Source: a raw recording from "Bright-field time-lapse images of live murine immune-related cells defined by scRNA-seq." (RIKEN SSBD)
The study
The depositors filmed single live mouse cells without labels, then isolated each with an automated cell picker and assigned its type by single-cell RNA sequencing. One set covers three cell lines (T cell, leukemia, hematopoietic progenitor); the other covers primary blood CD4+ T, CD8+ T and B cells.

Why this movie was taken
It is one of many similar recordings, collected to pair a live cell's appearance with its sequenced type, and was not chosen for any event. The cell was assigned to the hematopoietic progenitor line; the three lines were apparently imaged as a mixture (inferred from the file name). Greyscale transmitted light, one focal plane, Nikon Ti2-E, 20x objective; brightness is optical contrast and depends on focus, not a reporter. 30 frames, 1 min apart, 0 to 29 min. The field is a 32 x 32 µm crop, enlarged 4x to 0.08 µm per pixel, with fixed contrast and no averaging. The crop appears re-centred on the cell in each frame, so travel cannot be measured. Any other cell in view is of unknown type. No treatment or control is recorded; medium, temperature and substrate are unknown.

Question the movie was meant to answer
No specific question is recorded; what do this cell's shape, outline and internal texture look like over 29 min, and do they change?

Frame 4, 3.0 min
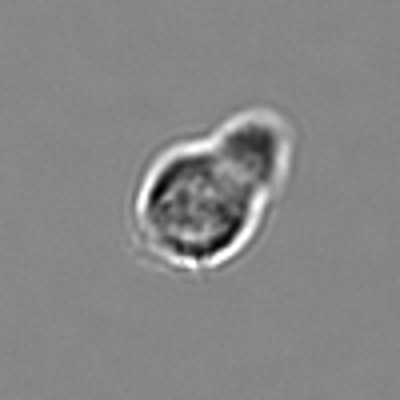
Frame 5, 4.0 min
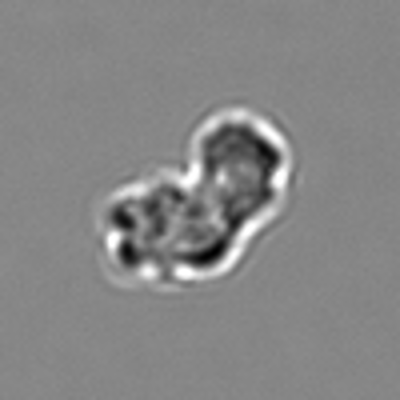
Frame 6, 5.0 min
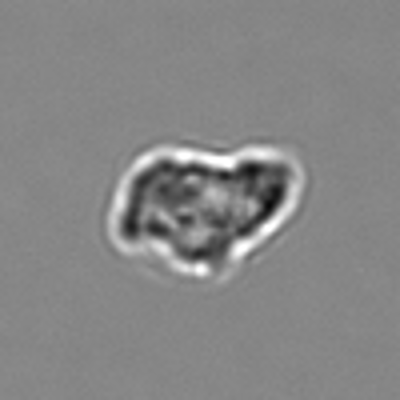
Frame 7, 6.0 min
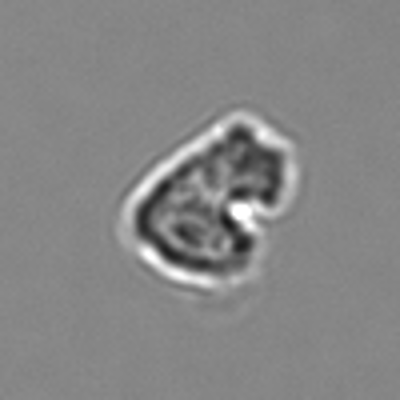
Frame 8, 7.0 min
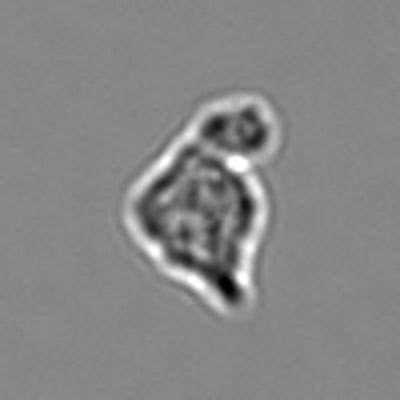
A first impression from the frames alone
The dominant lobe keeps roughly one direction through most of both active phases and returns to it after the compact phase. Seen in frames: from 3 to 10 min a lobe or narrowed end lies in the same general sector of the field, drifting from one diagonal through the field's long direction by roughly 60 to 90 degrees by eye, with 5 min the least clear. From 24 to 29 min, after 12 compact minutes, the cone, knob, lobe and final enlarged end again lie mainly in that sector, with one brief swing at 27 min. The 11 min lobe and the dense tails at 7 and 25 min lie roughly opposite. This qualifies my earlier notes, which stressed pole switching and no lasting axis: much of the change may be one axis whose lobe fills and empties. Inference: polarity could be remembered through rounding, or an outside cue such as flow, a gradient or substrate contact could set it. Two episodes could also agree by chance.

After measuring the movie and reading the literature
A blood progenitor's lobe mostly trails its travel
In one blood progenitor cell the main lobe mostly pointed to one side, and faint background texture shows that this was usually the side facing away from the cell's nearly straight travel, which continued while the cell was round, so the lobe's return may need no hidden memory; whether the cell crawled or drifted is untested.

Tests first. The claim needs a lobe angle that does not depend on choice, a chance control, and a link to travel. The angle does depend on choice: at frames 11, 26 and 27 the longest protrusion is opposite the broad lobe, and using it lowers second-phase agreement from R 0.98 to 0.34. Return against a random walk has p 0.01 to 0.14 by measure. Frames 1-3, also active, point elsewhere. Tests for drift against crawling, and for cell rolling, could not be run or found nothing trackable.

Within those limits the described sector is real: 27-114° in frames 4-10, and 69-102° for the broad lobe in frames 25-30.

Travel, thought lost because the crop follows the cell, can be recovered from faint background: 28 of 28 closures hold, and in another movie debris stays put to one pixel over five frames. The cell moved 46 µm right and 131 µm down. Its path was close to straight and went on during the compact phase, at 6.6 µm/min.

In the claimed frames the lobe trails in 14 of 14 by hand choice, 11 of 14 by longest point and 10 of 13 by excess area; outside them, in 3 of 6 by the first two measures. Frame-by-frame coupling in this movie is not significant, and its lobes do not match its own travel better than all mismatched travels. Support comes from five cells together, two cell types: protrusions trail on balance in 5 of 5 testable, and randomly turning each cell's lobes gives p = 0.0002, or 0.0003 without the main cell. That is why I put the trailing-end account at about 65% for this movie, not higher.

What is untested is the cause. Crawling with a uropod and drift with a trailing tether remain about equal. The compact cell moves as fast as the elongated one and straighter, which favours drift; changes of heading and the opposite travel of a leukemia cell favour crawling.

Could processing have made it? The movie has one focal plane and no averaging or projection. Re-centring hid the travel; using crop movement alone leaves the counts at 13/14 by hand and 11/14 automatically, so segmentation shifts do not create the relation. Crop rotation is not supported, stage drift is not excluded, and one-minute sampling hides short lobes.

The nearest paper opened, PMC7010256, reports rear uropods in hematopoietic cells and hidden polarity in round leukemia cells. What is left is one cell with a lobe direction set against recovered travel. This is a new case of a known kind, and memory through rounding is neither shown nor excluded.

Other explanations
1. Polarity remembered through rounding without continued travel (about 10%). For: sector agreement within 2-26° between frames 4-10 and 25-30. Against: travel continued, so no store in a resting cell is needed; cortical landmarks could not be followed.
2. Chance return, helped by choice of lobe (about 25%). For: random-walk p 0.07-0.14 in two of three measures; automatic choice breaks the second phase; frames outside the claim are 3/6. Against: the trailing relation over five cells.
3. External cue such as flow or a gradient: not separable from drift; no neighbours in view. Untested.
4. Stage drift: not excluded. Background and debris agree in other2, but whether the dish moved under the objective cannot be told. other6 goes the opposite way; the last steps of other5 are near zero. It does not predict a trailing lobe.
5. Rotating crop or repeated frames: not supported.
6. Lobe as leading pseudopod: less often true, 14/20 trailing by the automatic measure, but 6/20 lie within 60° of travel.

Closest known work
Nearest: PMC7010256 (opened at passages). Same: hematopoietic progenitors and CLL cells polarize with a rear uropod; spherical CLL cells can keep polarized CD50 and CXCR4. Differs: human cells, no direction compared before and after rounding, and polarized cells are faster than round ones, whereas here speeds are equal. Left as new: only one cell's lobe direction compared with recovered travel across a compact phase.
PMC7877599 (opened at passages): polarity memory of about 2 min in Dictyostelium, similar types in neutrophils. Differs: far shorter than the compact gap.
PMC5010735 (opened at passages): zebrafish progenitors alternate runs and tumbles, turning 56-68° between runs. Differs: those cells slow and turn; this one continues.
PMC2794375 (not opened, search text only): flotillins in the uropod of primitive hematopoietic cells.

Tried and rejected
Angles as proof of memory: depends on the pole chosen. One body axis: axial R 0.19-0.21 in the first phase, 0.86 in the last. Interior rotation tracking: at null level, control worked. Matching mosaics for a sensor-fixed pattern: no clear match above flipped controls. Registration with a 30 px search: some steps locked to zero or the edge, so repeated with closure. Travel in other2, other4 and other5 is incomplete (16, 13, 24 of 29 steps). Gain 3 and 5 views saturated. My first wording, '14 of 14 trailing', is kept only as the hand-chosen count.

